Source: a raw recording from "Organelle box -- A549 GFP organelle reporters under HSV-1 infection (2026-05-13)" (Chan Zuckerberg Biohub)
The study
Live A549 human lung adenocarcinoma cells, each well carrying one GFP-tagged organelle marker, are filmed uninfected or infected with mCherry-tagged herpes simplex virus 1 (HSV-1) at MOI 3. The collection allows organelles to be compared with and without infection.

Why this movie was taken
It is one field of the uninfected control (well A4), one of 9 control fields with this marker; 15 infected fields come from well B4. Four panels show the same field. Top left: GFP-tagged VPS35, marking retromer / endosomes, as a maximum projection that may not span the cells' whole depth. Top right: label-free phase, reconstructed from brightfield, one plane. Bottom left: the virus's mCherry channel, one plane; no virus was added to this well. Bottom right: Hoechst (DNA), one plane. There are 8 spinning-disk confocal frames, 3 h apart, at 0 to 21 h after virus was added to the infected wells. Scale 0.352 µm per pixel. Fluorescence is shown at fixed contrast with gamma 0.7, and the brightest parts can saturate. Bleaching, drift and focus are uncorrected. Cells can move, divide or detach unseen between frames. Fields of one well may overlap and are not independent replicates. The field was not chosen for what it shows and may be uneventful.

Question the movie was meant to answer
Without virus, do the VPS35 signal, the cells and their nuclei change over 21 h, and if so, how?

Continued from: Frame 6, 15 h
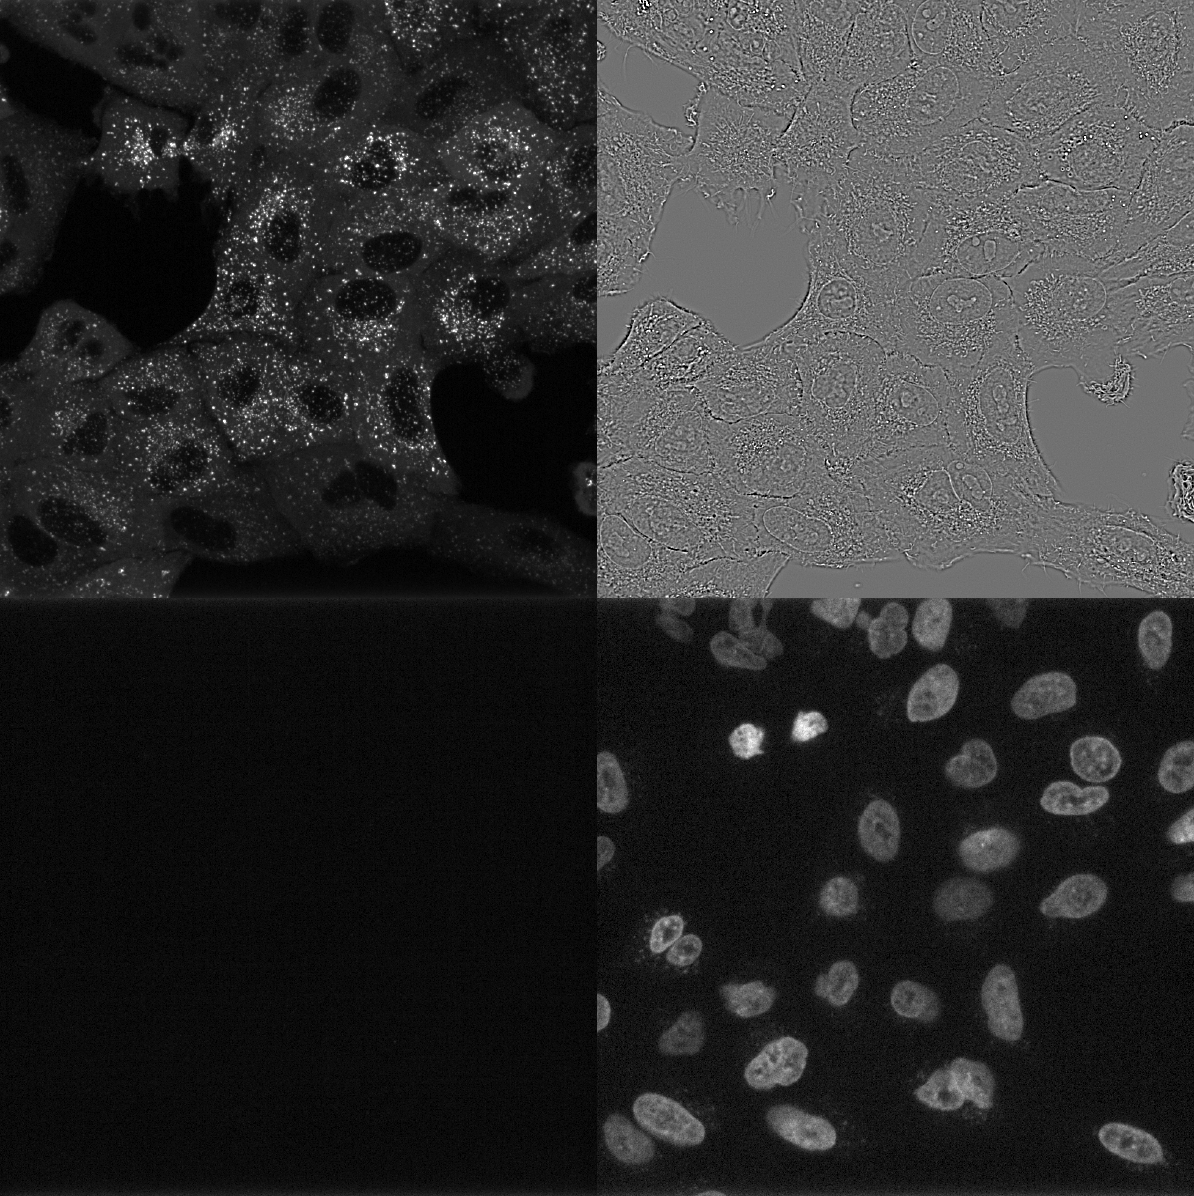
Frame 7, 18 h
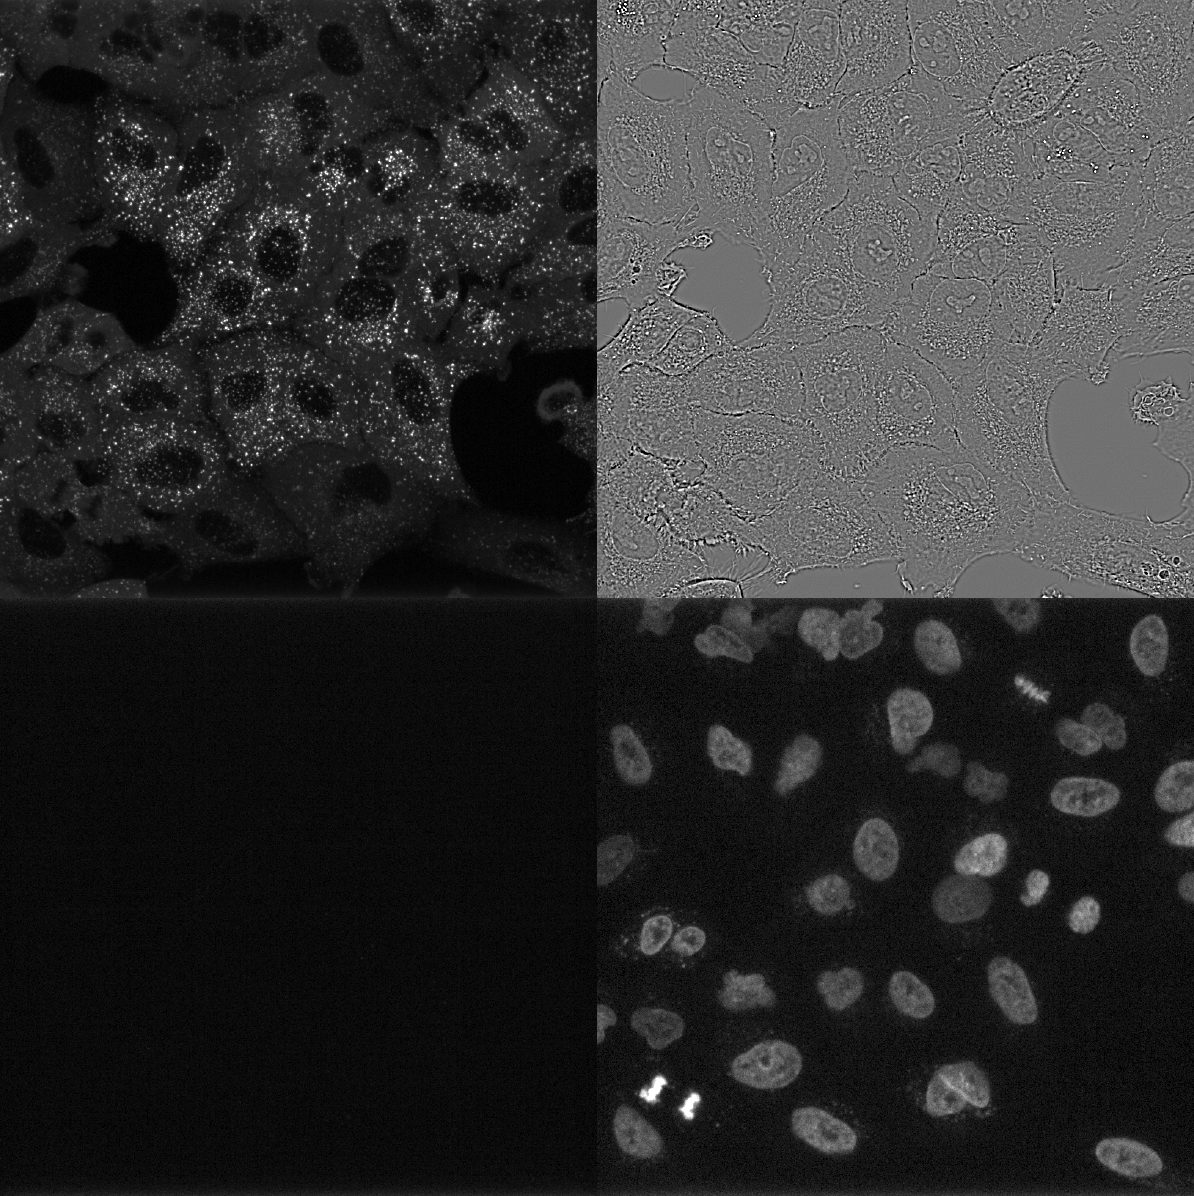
The cell population is clearly cycling now. One cell in the upper island is in metaphase, with a narrow chromosome plate inside a rounded body tethered by retraction fibres. In the lower island, two short, parallel, condensed bars mark late anaphase or early telophase. Three more cells have probably divided since 15 h. The clustered-VPS35 cell beside the opposite notch, its protrusion now withdrawn, has two small, bright nuclei in place of its teardrop-shaped one. In the upper island, a notched nucleus has given way to two dim, lobed ones, and a round nucleus in a granule-bearing cell to two with a cell boundary between them. Each daughter has its own VPS35 puncta, so mitosis appears compatible with keeping retromer on endosomes. Both bare gaps have shrunk, helped on the notch side by a ruffling cell entering from outside the field.

The daughters seen at 15 h have returned to interphase: their chromatin has decondensed into larger, dimmer nuclei, and their cells have flattened into the former gap. Their puncta have spread out from the tight clusters, so that crowding was transient. This recovery within 3 h makes "recent daughters" untenable for the compact pair, still small after 18 h.

The binucleate VPS35-poor cell now holds its two nuclei pressed together along a sharp crease. mCherry stays dark.

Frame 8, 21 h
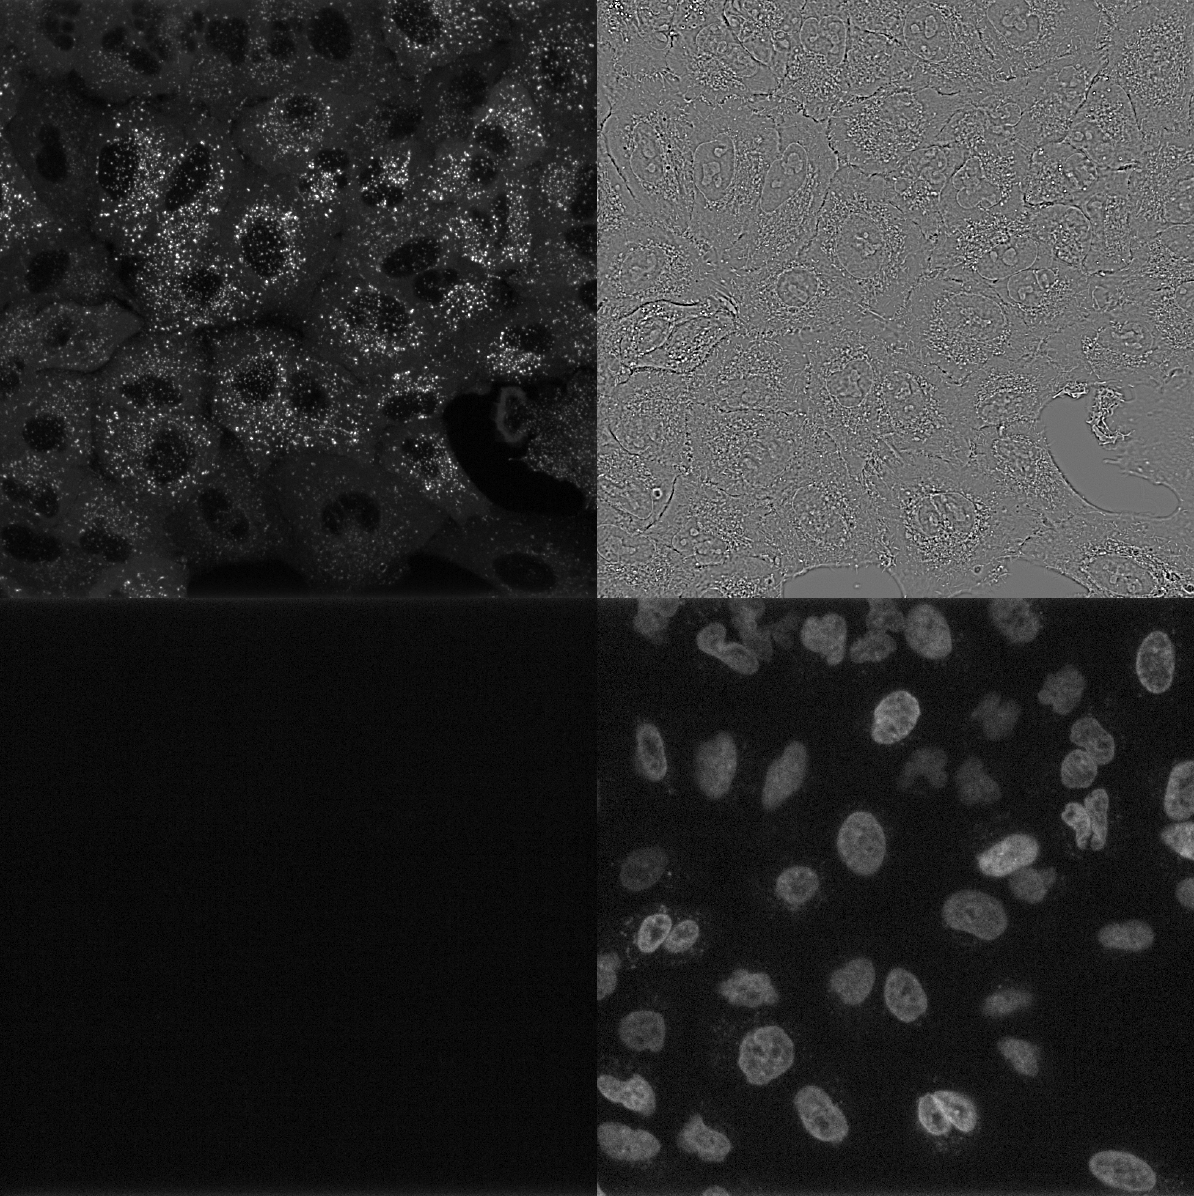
The island closes into a near-continuous epithelium by dividing and spreading. Both mitoses seen at 18 h appear to have finished: two separated interphase nuclei, dim and lobed, now lie near the former metaphase plate, and another separated pair replaces the anaphase bars. At the remaining notch, two smaller nuclei replace one long one, each surrounded by VPS35 puncta, so that margin cell probably divided between frames. In the upper island, a smooth oval nucleus has likewise given way to two slender, apposed nuclei with puncta on their outer sides, probably a fourth division. The earlier daughters beside the notch have decondensed and moved apart, one toward it.

The opposite gap is sealed. The compact pair has extended into it, so the pair is alive and motile. Its nuclei are still small, but their Hoechst intensity has fallen from over three times the field's typical nucleus at 0 h to less than twice, as expected if compact nuclei flatten. At the remaining gap, a thin lamella and its ruffled, puncta-poor knob have advanced. The creased pair of nuclei is now sharply cleft within one cell, which fits a stable binucleate cell that has not divided.

Over 21 h without virus, nuclei deform and divide while VPS35 stays punctate, regrouping with cell shape and division. mCherry stays dark, so these changes form the uninfected baseline.

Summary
Without virus, these A549 cells turn islands linked by a narrow neck into a near-continuous sheet by spreading, moving and dividing. From 0 to 12 h, margin cells pushed ruffled lamellae onto bare substrate while smooth concave borders, probably under contractile tension, formed between them. No division was seen until 15 h, when the leading edge cell had divided. By 18 h three more cells had probably divided, with one in metaphase and another in late anaphase or early telophase; by 21 h both mitoses had finished and two more cells had probably divided. One large gap closed and the other narrowed.

VPS35, the retromer core subunit, stayed in two pools: a cytosolic haze and puncta that are probably retromer-bearing endosomes. Puncta stayed mostly around nuclei and were sparse in advancing lamellae, though dim ones had entered one front by 9 h. In new daughters at 15 h they clustered mainly on the outer side of each nucleus, with fewer beside the shared boundary, and had spread out by 18 h. Endosome position thus followed cell shape and division, probably through microtubules, which were not imaged.

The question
The movie answers this well for one field. The cells change: their cover rises from about 61% to 91% of the field. Nuclei increase from about 40 at 12 h to about 50 at 21 h, which roughly eight divisions can largely explain, though cells also enter the field. Nuclei move and change outline; phase and VPS35 voids confirm some rounding, while the single Hoechst plane limits finer claims. VPS35 remains punctate: the punctate share of its signal stays near 40%. Its mean level over cells falls by about a quarter while its sum over the field stays level or rises slightly, so spreading dilutes the signal with no sign of general loss; bleaching and new expression could offset each other. Two other control fields behave alike. The 3 h intervals cannot show rapid endosome traffic. mCherry stays at background, whereas it rises clearly in an infected field.

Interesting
First, the compact pair keeps small nuclei, together about the area of one typical nucleus, for 21 h, yet extends late. Their Hoechst brightness drops from over three times typical to less than twice, and VPS35 puncta are about as dense there as elsewhere. They could be quiescent, stressed, lower in DNA content or simply less spread. Measure integrated DNA in z-stacks, with Ki-67 and p21 staining.

Second, retromer puncta gather on the outer, former-pole side of both daughters at 15 h and disperse by 18 h. Endosomes may collect around centrosomes, with a minority serving late cytokinesis. I am fairly confident of the pattern, but it is one clear division. Film at 2 min intervals with centrosome, tubulin and midbody markers, then perturb microtubules or VPS35.

Third, faint Hoechst specks surround some nuclei, including the compact pair by 6 to 9 h. They could be dye in lysosomes, mitochondrial DNA or small DNA fragments. I am moderately sure they are real and unsure of their identity. Co-image LysoTracker and a mitochondrial marker, and stain for double-stranded DNA with a DNase control.

